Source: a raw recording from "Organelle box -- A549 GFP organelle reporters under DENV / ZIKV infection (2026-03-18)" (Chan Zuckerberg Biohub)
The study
Live A549 human lung adenocarcinoma cells, each well carrying one GFP-tagged organelle marker, were imaged in 3D every 6 hours on a spinning-disk confocal in two uninfected wells, one Dengue-infected well and one Zika-infected well.

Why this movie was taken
It is one of 16 uninfected control fields for the TOMM70 marker (wells A2 and B2; this one is A2), for comparison with 8 Dengue and 9 Zika fields. It was not chosen for what it shows and may be uneventful. Left panel: GFP-tagged TOMM70 (mitochondrial outer membrane), a maximum projection that may not span the cells' whole depth, gamma 0.7, fixed contrast; the brightest parts can saturate. Right panel: the same field in label-free phase, one plane, reconstructed from brightfield. There is no nuclear, membrane or infection channel. Scale 0.353 µm per pixel. Only 4 frames, at 0, 6, 12 and 18 h after the first frame; cells can move, divide or detach unseen between frames. There is no correction for bleaching, drift or focus. Fields of one well may overlap and are not independent replicates.

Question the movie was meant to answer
Without virus, how do the mitochondrial marker's distribution and brightness, and the cells' number, shape and arrangement, compare across the four time points?

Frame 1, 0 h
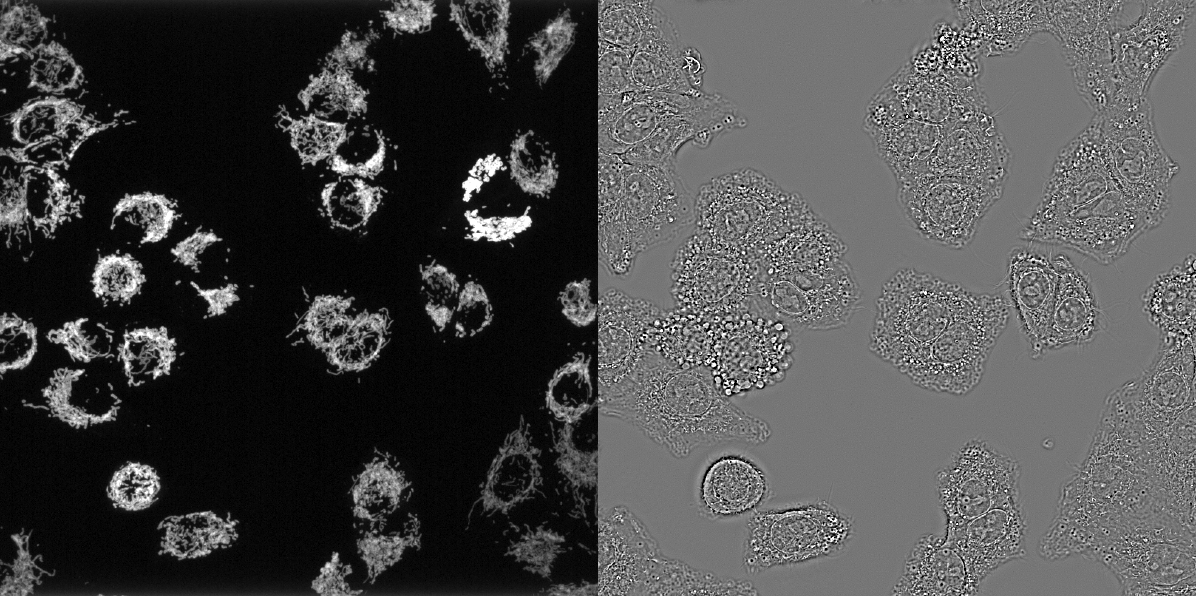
These A549 cells, an epithelial line from a human lung adenocarcinoma, carry GFP on TOMM70, a receptor in the mitochondrial outer membrane. TOMM70 takes precursor proteins from cytosolic Hsp70/Hsp90 and passes them to the import pore; in other work its link to Hsp90 also supports MAVS antiviral signalling (PMC12667937). The marker therefore outlines mitochondria, whose form reflects fusion, fission and transport along microtubules. Dengue and Zika have been reported to impair fusion (PMC4696832, PMC7785723), so this uninfected field shows how much changes through growth and division alone.

At the start, spread epithelial islands cover about 60% of the substrate. Most cells hold a dense network of short tubules around a dark nucleus, often heavier on one side, with a few threads reaching into a thin, mitochondria-poor periphery. Expression varies: two adjoining cells near the upper right are far brighter. Their nuclei face each other across a shared border and each cell's mitochondria lie on the far side, so they are probably sisters that inherited high TOMM70-GFP, though saturation hides fine structure. One cell below the left-hand island has rounded up, its mitochondria packed around an irregular dark centre; it is probably in mitosis, but without a DNA marker detachment remains possible. A compact neighbouring pair right of centre may be recent daughters. Two neighbours in the left island are crowded with refractile granules or blebs, yet their mitochondria remain tubular. A similar mass at the top of the upper-central island, with blurred mitochondria, may be a detaching or dying cell.

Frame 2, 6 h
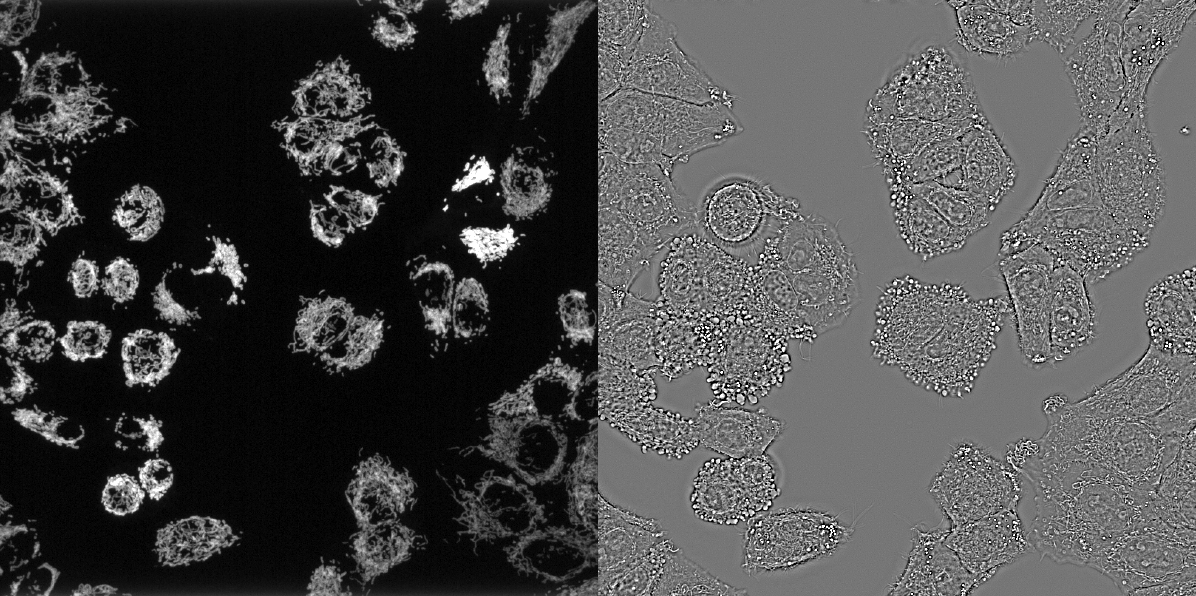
The cells keep dividing, and both daughters receive mitochondria. Where the rounded cell sat below the left island, two small, mitochondria-rich cells now lie side by side and have begun to flatten. This supports mitosis over detachment, though the division fell between frames. A compact cell within the island has probably divided too, as two smaller networks occupy its place, and the lowest cell of the upper-central island has given way to two networks and two nuclei split by a straight border. At the left island's upper edge, a cell whose mitochondria formed a crescent has rounded up, tethered by fine retraction fibres. Its mitochondria fill the cell body except for a narrow cleft, perhaps chromosomes at metaphase excluding organelles.

The granule-crowded cells are no less blebbed, but still hold tubular networks, which argues against rapid death. Refractile granules or blebs now line more cell margins, although thin edges were less sharply focused at 0 h, and a gap has opened in the left island, possibly through contraction or rounding. The blebbed mass that bridged the upper-central island to the sheet above is largely gone and the bridge has broken, so one cell may have been lost. Right of centre, the compact pair now touches the islands on both sides. The two brightest cells keep their mitochondria on the sides away from their shared border, while the spread cells at lower right remain dim with long tubules. Marker expression still differs by cell, with no field-wide mitochondrial collapse.

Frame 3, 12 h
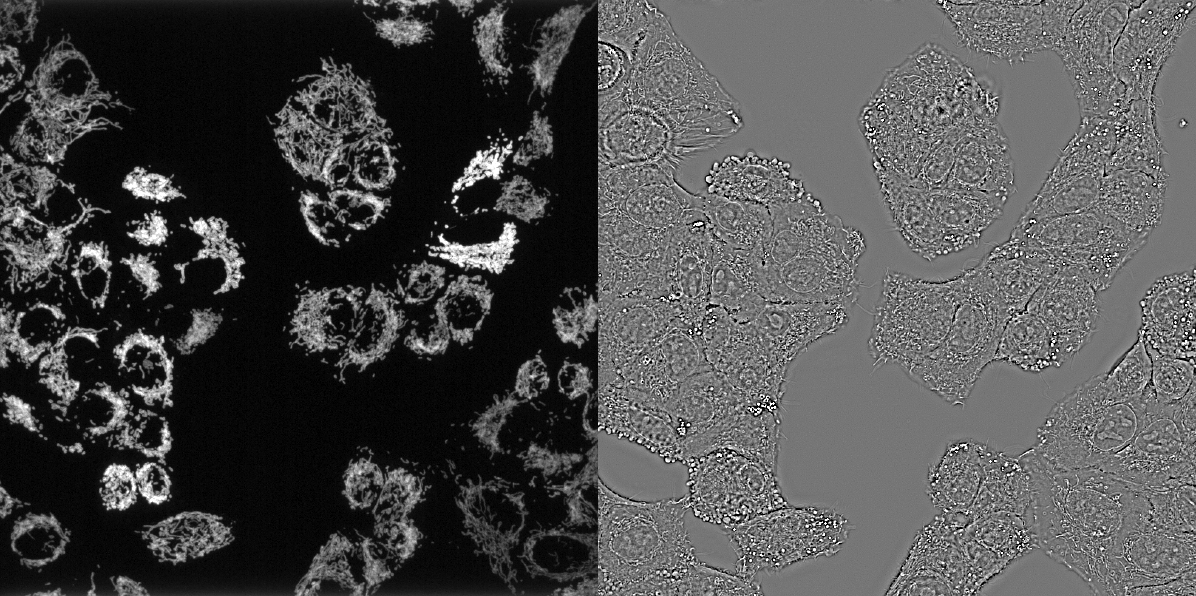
The uninfected cells are flattening, spreading and still dividing, covering about 73% of the substrate against 67% at 6 h. Two cells at the edge of the upper-left sheet have rounded up, and one stays anchored by a fan of straight retraction fibres to its former edge; both are probably in mitosis. In the left island the gap has closed and the island has merged with that sheet, while refractile granules or blebs have thinned around the formerly crowded cells. They persist on the island's top and lower-left cells and on the pair below it. This weakens any link between those granules and progressive death; they were probably tied to reversible retraction. As cells thin, mitochondria that ringed or filled compact bodies gather into crescents beside clear nuclear zones.

The rounded cell with the cleft has gone, and two compact mitochondrial networks occupy its area, supporting mitosis. Similar small pairs at lower right and bottom centre suggest further unseen divisions. Right of centre the pair has become three networks, probably another division, and contacts begun by 6 h have broadened until its borders fuse with islands on both sides.

In the two brightest cells, the mitochondria have spread into broader arcs, the lower one widening by about a quarter in area; this fits flattening. In a cell at the left island's right margin, one coarse, stubby mitochondrial arc borders two nuclei, so it may be binucleate or an overlapping pair. Tubules persist elsewhere, and brightness still varies mainly between cells.

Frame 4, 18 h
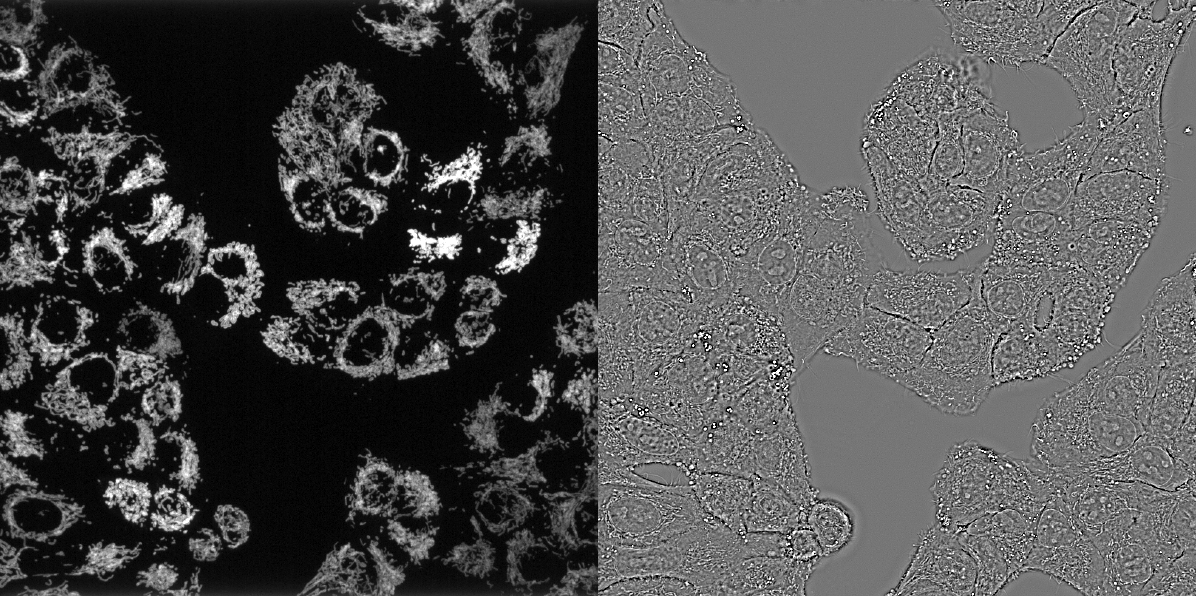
The uninfected cells keep dividing and spreading, and separate islands are joining into a continuous epithelial sheet that covers about 81% of the substrate. The left island has advanced into contact with the central cells, while the upper-central island now touches the cell strip to its right, nearly encircling a pocket of bare substrate. Migration, spreading and added cells probably all contribute.

Both rounded cells of the upper-left sheet are gone; compact networks in their area suggest division, though neighbours may have moved in. Near the lower edge of the left island, two small, rounded cells of unequal apparent size now sit where a spread cell lay; they may be late-mitotic daughters, though detachment is possible. The neighbouring older pair has flattened, lost its bleb rim and spread, but still shares a border. The lower of the two brightest cells has probably divided: its single arc is now two patches, each beside its own nucleus, both retaining very high signal. Right of centre, three networks have become four and the left of the two central cells has become two.

Margin blebs in the left island have kept receding, while small bright granules are scattered inside some cells, slightly more than at 12 h. Mitochondria there remain mostly tubular, but the leading-edge cell with two nuclei now holds short, ring-like mitochondria. They may be curled tubules, or swollen ones whose labelled outer membrane shows as an outline; their stubby form was already visible at 12 h. No field-wide collapse or consistent brightness change is evident over 18 h.

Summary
TOMM70 sits in the mitochondrial outer membrane and helps receive precursor proteins for import, so its GFP tag shows how A549 cells arrange mitochondria as they grow, spread and divide. At 0 h, separate islands held mostly perinuclear tubular networks, and one cell below the left island was rounded. By 6 h, two small cells occupied its place, consistent with division and shared inheritance of mitochondria. Another cell had rounded at the left island's upper edge, blebs and a gap suggested local retraction, and a blebbed cell mass that had bridged two islands was largely gone. By 12 h the gap had closed, many blebs had receded, and compact networks near the second rounded cell's position suggested another division; two more cells had rounded in the upper-left sheet. Cells right of centre, in contact since 6 h, had merged borders. By 18 h the left and central islands touched, other contacts nearly encircled bare substrate, and two small rounded cells suggested late mitosis, though detachment remains possible. Tubular networks persisted throughout, with local differences in form.

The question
The movie answers partly. Without virus, mitochondria remain mainly perinuclear and tubular in all four frames, more compact in rounded cells and more extended in spread ones. Brightness differs strongly between cells, but the typical mitochondrial signal changes by less than about 10% in displayed grey level over 18 h; saturation, cell thickness and uncorrected bleaching or focus limit that comparison. Mitochondria-bearing area grows from about 20% to 31% of the field and cell cover from about 62% to 81%, similar to two other uninfected fields. Cell number appears to rise, with probable divisions in every interval, but no nuclear marker permits a firm count, and cells may cross the edges. Shape and arrangement are clearest: 12 and 18 h show flatter cells and joined islands. Fields of one well are not independent replicates, so variation among uninfected cells is not established.

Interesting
1. The brightest mitochondria belong to two adjoining cells from 0 to 12 h and to three at 18 h, each with its own nucleus. The lower cell probably divided, and both daughters kept high TOMM70-GFP. Confidence is moderate: the division itself was not seen. Whether excess marker also promotes clumping is unresolved, since saturation hides structure. Frequent imaging with a nuclear marker, lower exposure and graded expression would test both.

2. Refractile blebs line left-island margins most at 6 h and recede by 18 h, when small internal granules are slightly more numerous than at 12 h, while tubules persist. Reversible membrane blebbing, vacuoles or lipid droplets could explain this, and blebs and granules may be different things. Confidence is moderate for the later fall, lower for the 0 to 6 h rise because edge focus differs, and low for identity. Membrane, lipid and caspase reporters would distinguish these, with myosin inhibition testing contractility.

3. A leading-edge cell where islands meet, apparently with two nuclei, holds stubby mitochondria at 12 h and ring-like ones at 18 h. Since the change began before the contact, contact alone is a weak explanation; fission, swelling, expression level or stress could produce it. Confidence is low, from one cell. Faster 3D imaging with matrix and membrane-potential markers, and DRP1 inhibition, would test this.

